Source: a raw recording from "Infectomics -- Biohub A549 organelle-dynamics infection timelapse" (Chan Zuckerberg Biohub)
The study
Live A549 human lung adenocarcinoma cells carrying fluorescent reporters are imaged in 3D over time on Mantis, a label-free and light-sheet microscope, to collect organelle dynamics with and without flavivirus infection. With this marker, 4 uninfected fields (well A3) and 16 Zika virus fields (MOI 5, well B3) were filmed.

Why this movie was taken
It is an uninfected control field; no virus or vehicle was added. Left panel: fluorescence, green = TOMM20 (mitochondria; inferred from the plate's name and signal pattern, as the archive labels every well G3BP1), magenta = pAL17, a viral infection reporter. From general knowledge, such sensors are anchored in the endoplasmic reticulum and move into the nucleus when cut by the viral protease. Right panel: label-free phase, same field, one plane. 67 frames, 30 min apart, 3 to 36 h after the other wells were infected; 0.227 µm per pixel. Fluorescence is a projection that may not span the cells' whole depth, shown with gamma 0.7 and fixed contrast; bright parts can saturate. Bleaching, drift and focus are uncorrected. Fields of one well may overlap. Nobody chose this recording for what it shows.

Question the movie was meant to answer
Without virus, how do the cells, their mitochondria and the reporter's brightness and location behave over this period, as a baseline for infected wells?

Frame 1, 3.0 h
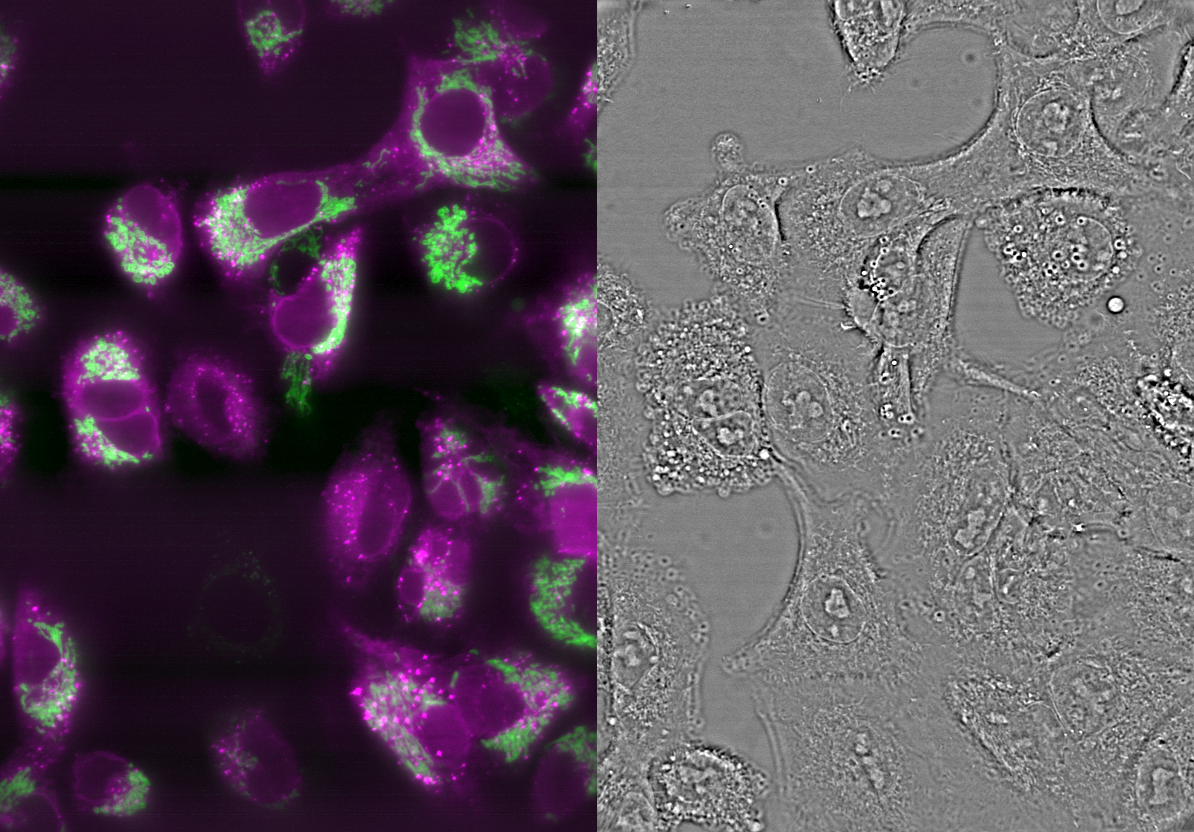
These are A549 lung adenocarcinoma cells, an epithelial line that spreads, crawls and divides on the substrate. TOMM20, a receptor of the outer-membrane import complex, marks their mitochondria, whose fission, fusion and transport along microtubules set the network's shape. pAL17 is probably an ER-anchored sensor that a flavivirus protease would cut; in a published sensor of this kind, cleavage frees a fluorescent protein with a nuclear localization signal, and uninfected cells show no nuclear rise [PMC9640912]. Without virus, this field tests how stable both readouts are when cells simply grow, move and age under illumination.

At 3 h the cells form a loose, subconfluent sheet with cell-free gaps. Nearly all are flat and in interphase, with intact nuclear outlines and prominent nucleoli in phase, and none is clearly mitotic. Mitochondria crowd beside the nucleus as short tubules and loops, and one cell extends them as long filaments. Some cells look less ordinary: two nuclei at the left, each with its own mitochondrial cap, are either one binucleate cell or two cells pressed together, and another cell carries many round vesicles or droplets beside compact mitochondria.

Reporter levels differ widely between cells, and some show little of either marker. pAL17 outlines nuclei and forms cytoplasmic puncta, perhaps aggregates or lysosomes. Several nuclei look filled, yet most remain dimmer, at about 0.4 to 0.8 of the cytoplasm around them. With no virus present, this may be ER projected over the nucleus or free reporter, so a hazy nucleus alone cannot indicate infection.

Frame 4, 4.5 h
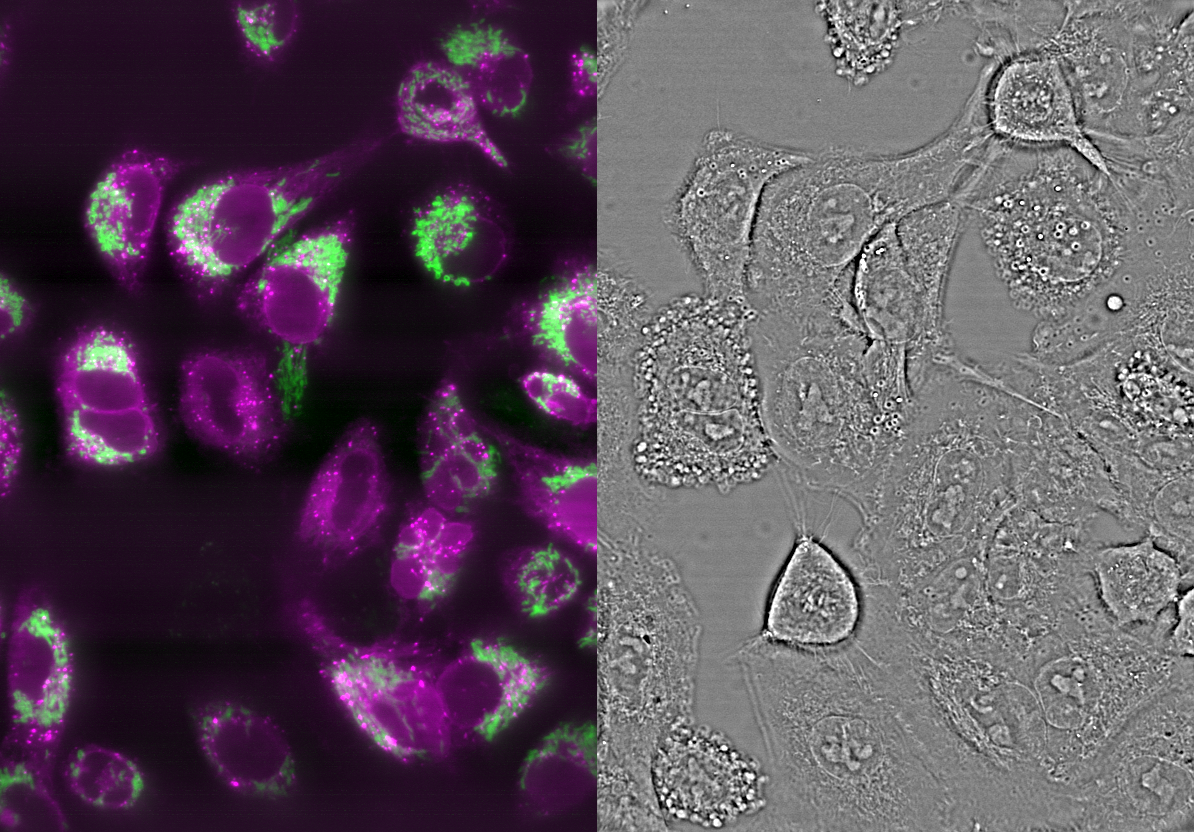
Several cells leave interphase shape and enter what is probably mitosis, so this uninfected sheet is still proliferating. The strongly labelled cell at the upper gap and the nearly unlabelled cell at the lower gap stay spread until about 4 h, their edges drawing in. Within the next half hour both contract into compact, phase-bright bodies tethered by thin retraction fibres, and their clear nuclear outlines and nucleoli are lost. In mitosis generally, adhesions disassemble while cortical actomyosin and rising pressure round the cell; detachment under stress is less likely, since there is no blebbing. A third cell had rounded by 4 h; by 4.5 h it may have divided, but its possible sister is cut off by the field edge.

In the upper cell, mitochondria and pAL17 now fill the smaller body together and surround a central area. Rounding can thus change reporter distribution without protease. Interphase neighbours rearrange mitochondria around their nuclei, but no field-wide nuclear shift of pAL17 appears.

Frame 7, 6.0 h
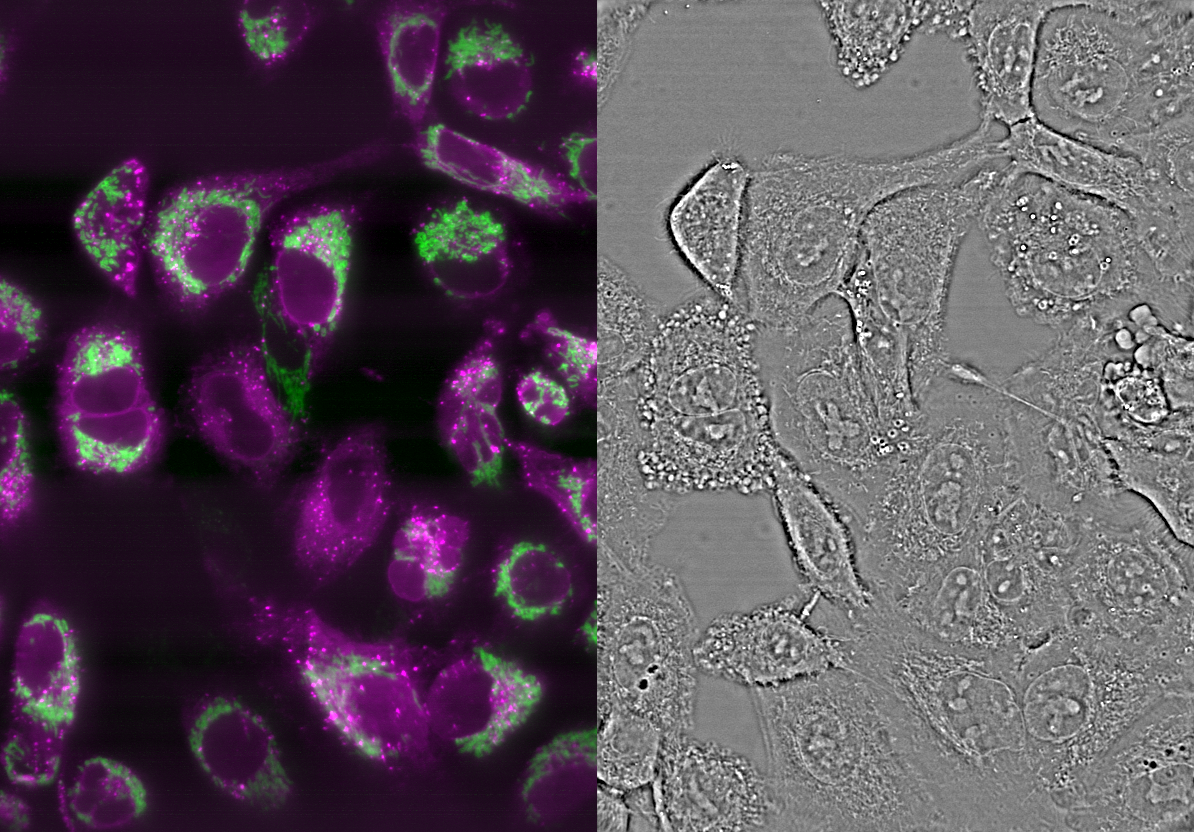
The two cells that had rounded complete division, which confirms mitosis rather than stress detachment. Each is a pair of compact daughters by 5 h, and by 5.5 h the daughters are spreading and elongating as they rebuild adhesions; the lower pair still shares a thin strand, probably the midbody bridge. In the upper daughters, mitochondria re-form long filaments around nuclei visible again, and pAL17 returns to a perinuclear pattern with modest nuclear signal. The third rounded cell has also flattened and regained nucleoli.

The cell bordering the left gap now contracts between 5.5 and 6 h. Its mitochondria scatter through the body and its pAL17-filled nucleus is no longer distinct, so it is probably entering mitosis.

At the right edge, a cell that rounded by 5.5 h, its mitochondria dispersed, lies by 6 h among large blebs beside a compact, vesicle-laden cell. This could be cytokinetic blebbing or apoptosis of either cell. Elsewhere, nuclear pAL17 shows no collective rise.

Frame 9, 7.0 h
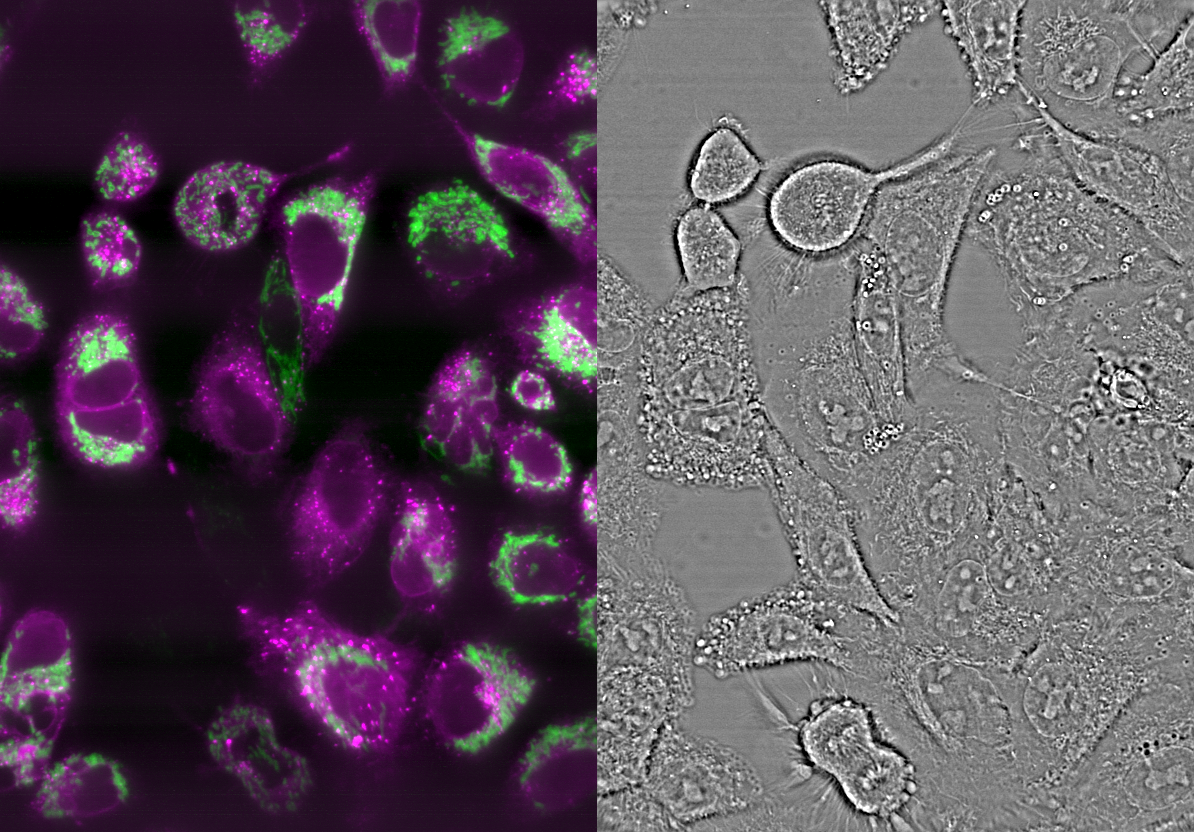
Division continues in this uninfected sheet. The cell by the left gap has split into two compact daughters by 7 h, confirming its suspected mitosis; mitochondria and pAL17 are shared between both. Its neighbour goes from spread at 6.5 h to rounded by 7 h, still tethered by a long process. Its mitochondria have scattered into short fragments, in general a result of mitotic fission that helps partition them. A central slit excludes both markers, probably aligned chromosomes seen edge-on. Its formerly pAL17-filled nucleus is gone, so envelope breakdown probably released that signal.

The cell near the lower edge moves faster: interphase at 6 h, contracting without a distinct nucleus at 6.5 h, and pinched by a cleavage furrow at 7 h, with retraction fibres and blebs at its poles, where cortical tension commonly vents.

At the right edge, a cell with a strongly pAL17-filled nucleus had drawn in its edges and lost that nucleus at 6 h. By 6.5 h a compact daughter with a re-formed nucleus lies joined to what is probably its sister, cut off by the field edge, and by 7 h it is flat with mitochondria around its nucleus. Above it, the cell that had rounded at 5.5 h is flat again with a nucleus and the large blebs are gone, so they probably came from its cytokinesis. The compact vesicle-laden cell between them shrinks further without spreading, and its state remains unclear. Elsewhere, nuclear pAL17 shows no collective rise.

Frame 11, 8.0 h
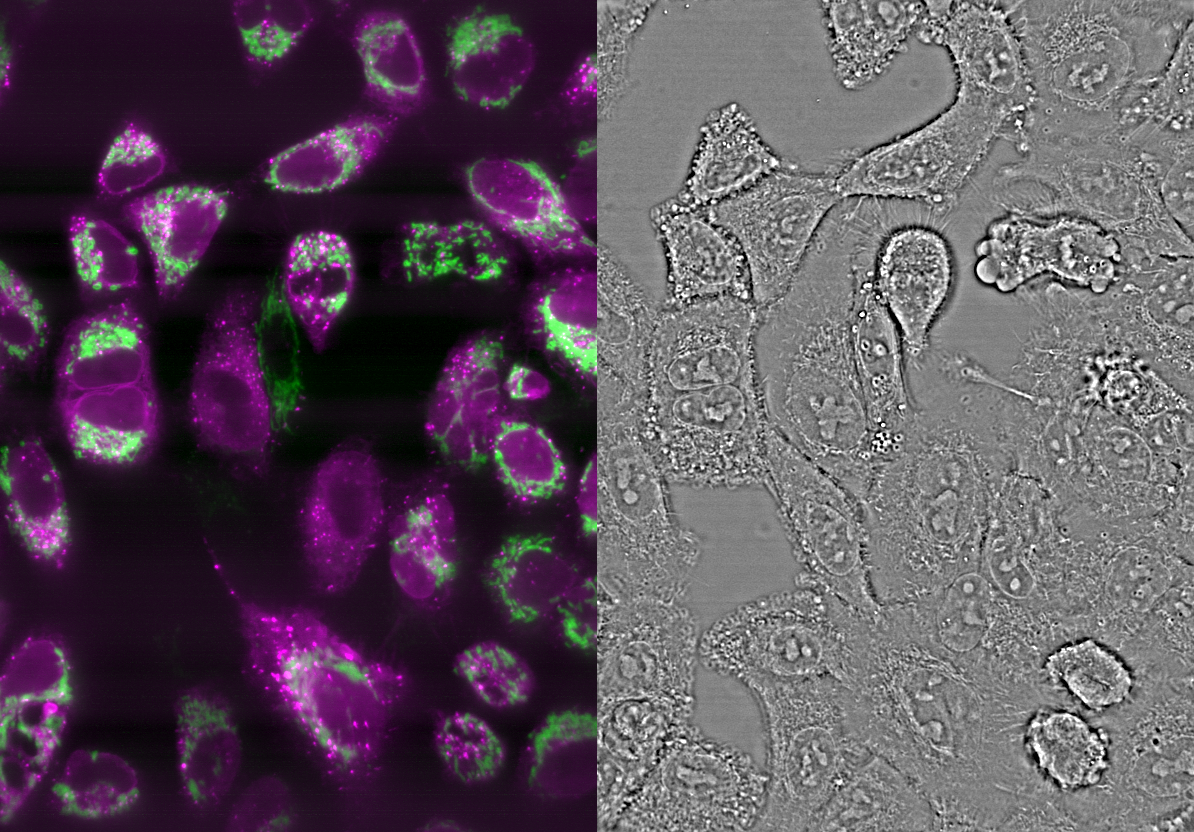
The uninfected sheet keeps dividing, with metaphase to spread daughters taking an hour or less. The tethered cell with the central slit is already two daughters by 7.5 h, and by 8 h both have spread, with mitochondria wrapped around re-formed nuclei, which supports reading the slit as chromosomes. The mitochondria-rich cell beside the inner gap rounds by 7.5 h, its mitochondrial cap broken into scattered fragments, then elongates with polar blebs by 8 h, probably in anaphase or cytokinesis. A lower-right cell goes from interphase to rounded to two compact daughters.

The cell between them contracts into a teardrop by 8 h. Its pAL17-filled nucleus gives way to a dark area excluding both markers, probably condensed chromosomes after envelope breakdown. In the spread daughters, pAL17 fills nuclei again, suggesting re-import of a soluble pool, although overlying ER could contribute.

The shrunken right-edge cell persists without fragmenting, and a pAL17-filled compartment, perhaps its nucleus, is now clearer, so its death remains unproven.

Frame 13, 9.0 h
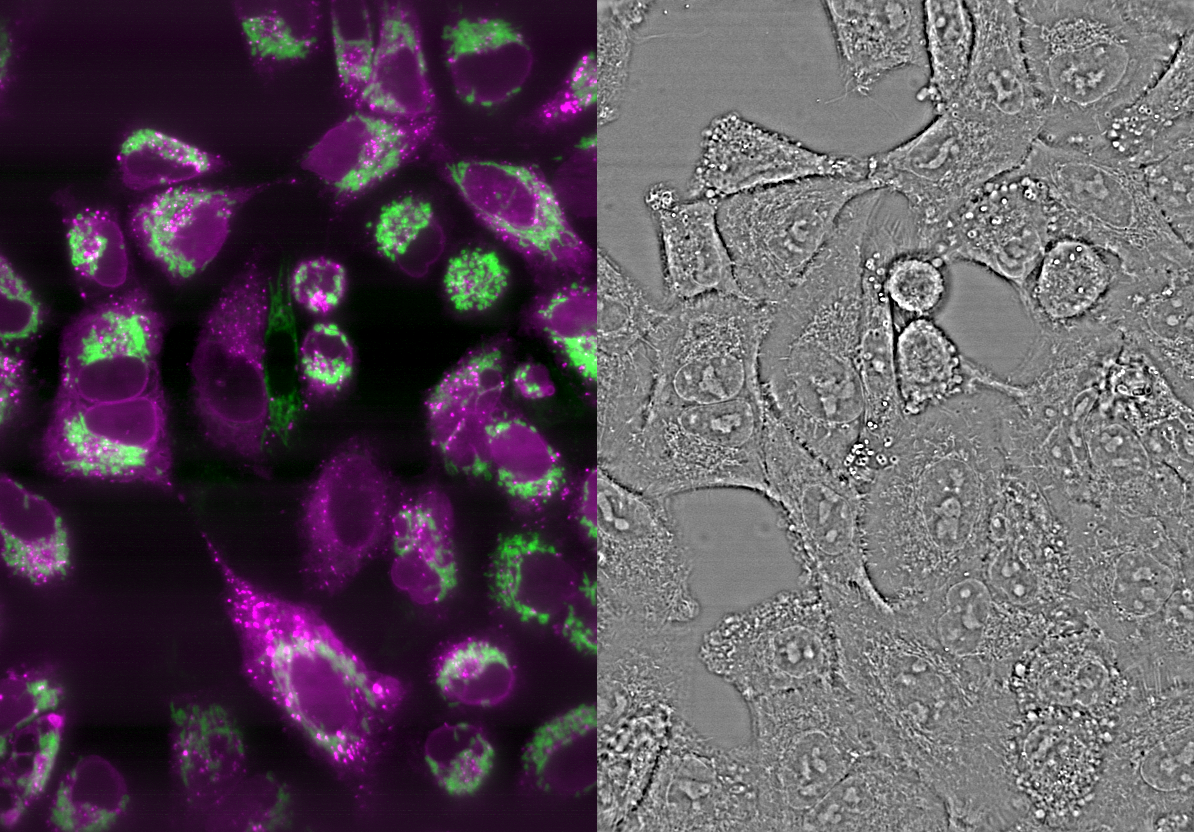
The sheet continues through mitotic exit. The teardrop cell is still one rounded body at 8.5 h, its mitochondria dispersed throughout, and by 9 h it is two compact daughters, which confirms the suspected mitosis. Both receive mitochondria and pAL17 puncta, apparently in unequal proportions, as expected if organelles are partitioned largely by chance.

The mitochondria-rich cell had completed cleavage by 8.5 h, but its daughters diverge. One flattens and gathers mitochondria beside its nucleus, while its sister stays rounded and packed with mitochondria at 9 h, so adhesion recovery differs between sisters. The lower-right daughters spread quickly, with nucleoli visible again.

In the flattened daughter, the new nucleus looks dark at 8.5 h and faintly pAL17-filled at 9 h; the lower-right daughters also have filled nuclei by then. The clearest case is the right-edge daughter born by 6.5 h: its nuclear pAL17 climbs from about 0.85 of the surrounding cytoplasm at 7 h to about 1.2 times it at 9 h. This timing favours import of a soluble pool after envelope re-formation, and because the nucleus now outshines the cytoplasm, ER lying over it is a weaker explanation. Nondividing neighbours show no collective nuclear rise. The shrunken right-edge cell persists, its fate still unclear.

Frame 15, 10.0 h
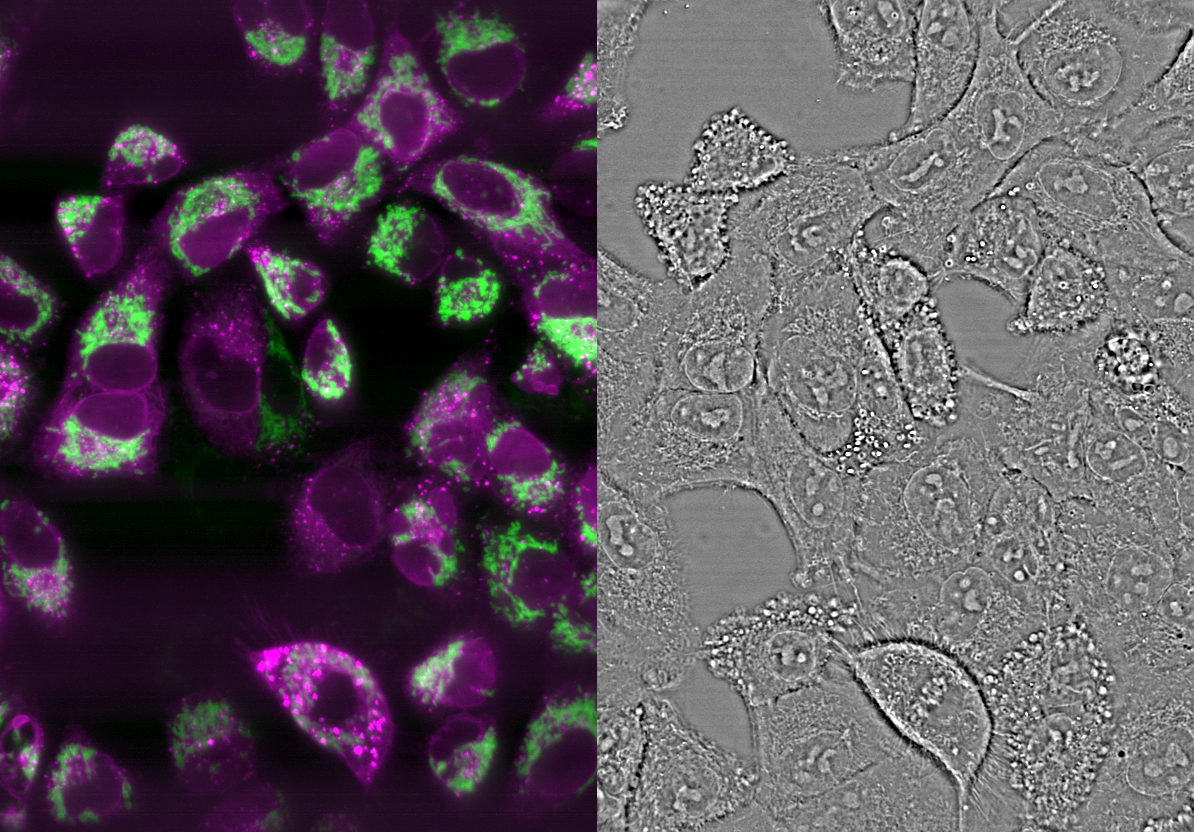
The strongly pAL17-labelled cell near the lower edge probably enters mitosis. It is still broadly spread with a pAL17-filled nucleus at 9.5 h, then contracts within half an hour into a spindle-shaped body anchored by retraction fibres. Its nuclear outline is gone and a central area excludes both markers where phase shows a textured patch, probably condensed chromosomes. Its mitochondria disperse among bright pAL17 puncta, which now look more concentrated, partly because the cell is thicker.

The teardrop cell's daughters repeat the earlier nuclear sequence: their centres are dark at 9 h, pAL17 fills them by 9.5 h as mitochondria shift to one side, and both elongate by 10 h. This again fits re-import after envelope re-formation, without protease. The lagging mitochondria-rich sister spreads by 10 h, so its adhesion recovery was delayed rather than blocked.

A cell at the upper gap retracts its long tail, probably migrating. The right-edge vesicle-laden cell becomes a tighter cluster, favouring death without proving it. Nondividing cells still show no collective nuclear rise.

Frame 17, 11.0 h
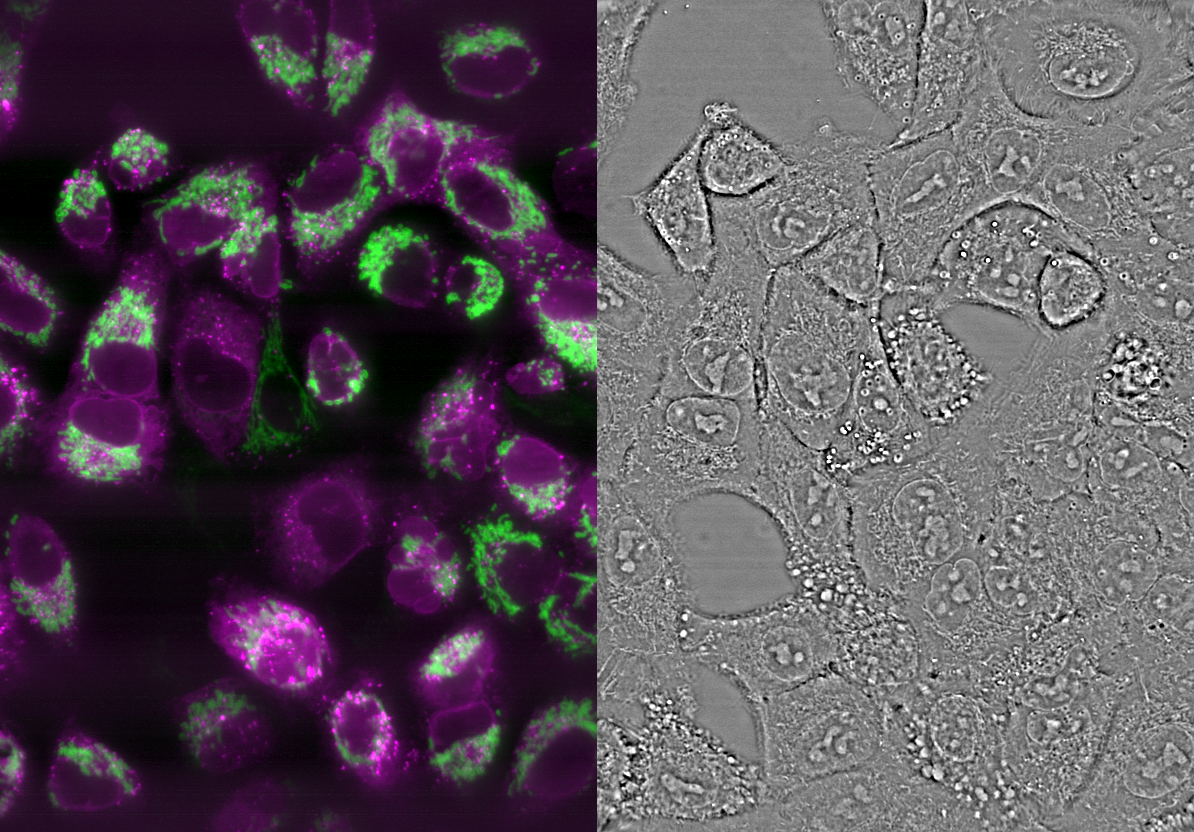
The strongly pAL17-labelled cell completes division, confirming mitosis: two daughters are present by 10.5 h, and by 11 h they have flattened into the sheet with mitochondria around re-formed nuclei. The upper daughter keeps brighter pAL17 over its nucleus, while its sister is smaller and dimmer there; unequal inheritance, cell thickness or overlying puncta could explain this without protease. In the right-edge daughter born by 6.5 h, the nuclear excess was short-lived: nuclear pAL17 peaked at about 1.3 times the surrounding cytoplasm at 9.5 h and is back to about 0.8 by 11 h, as an imported pool that leaks out, dilutes or is degraded would do.

Other young cells are still reorganizing their adhesions. One teardrop-cell daughter wedges between neighbours and flattens, its mitochondria gathering on the upper side of its nucleus; its sister remains at the inner gap, and the long process beside it is withdrawn by 11 h. The mitochondria-rich sister, which had spread by 10 h, contracts again and its mitochondria form a crescent, so its recovery was reversible. Two cells at the upper-left gap also lose their ruffled margins and contract. Persisting nuclei argue against mitosis; shifting adhesion or contractility is likelier.

The right-edge vesicular cell persists, and nondividing cells show no collective nuclear pAL17 rise.

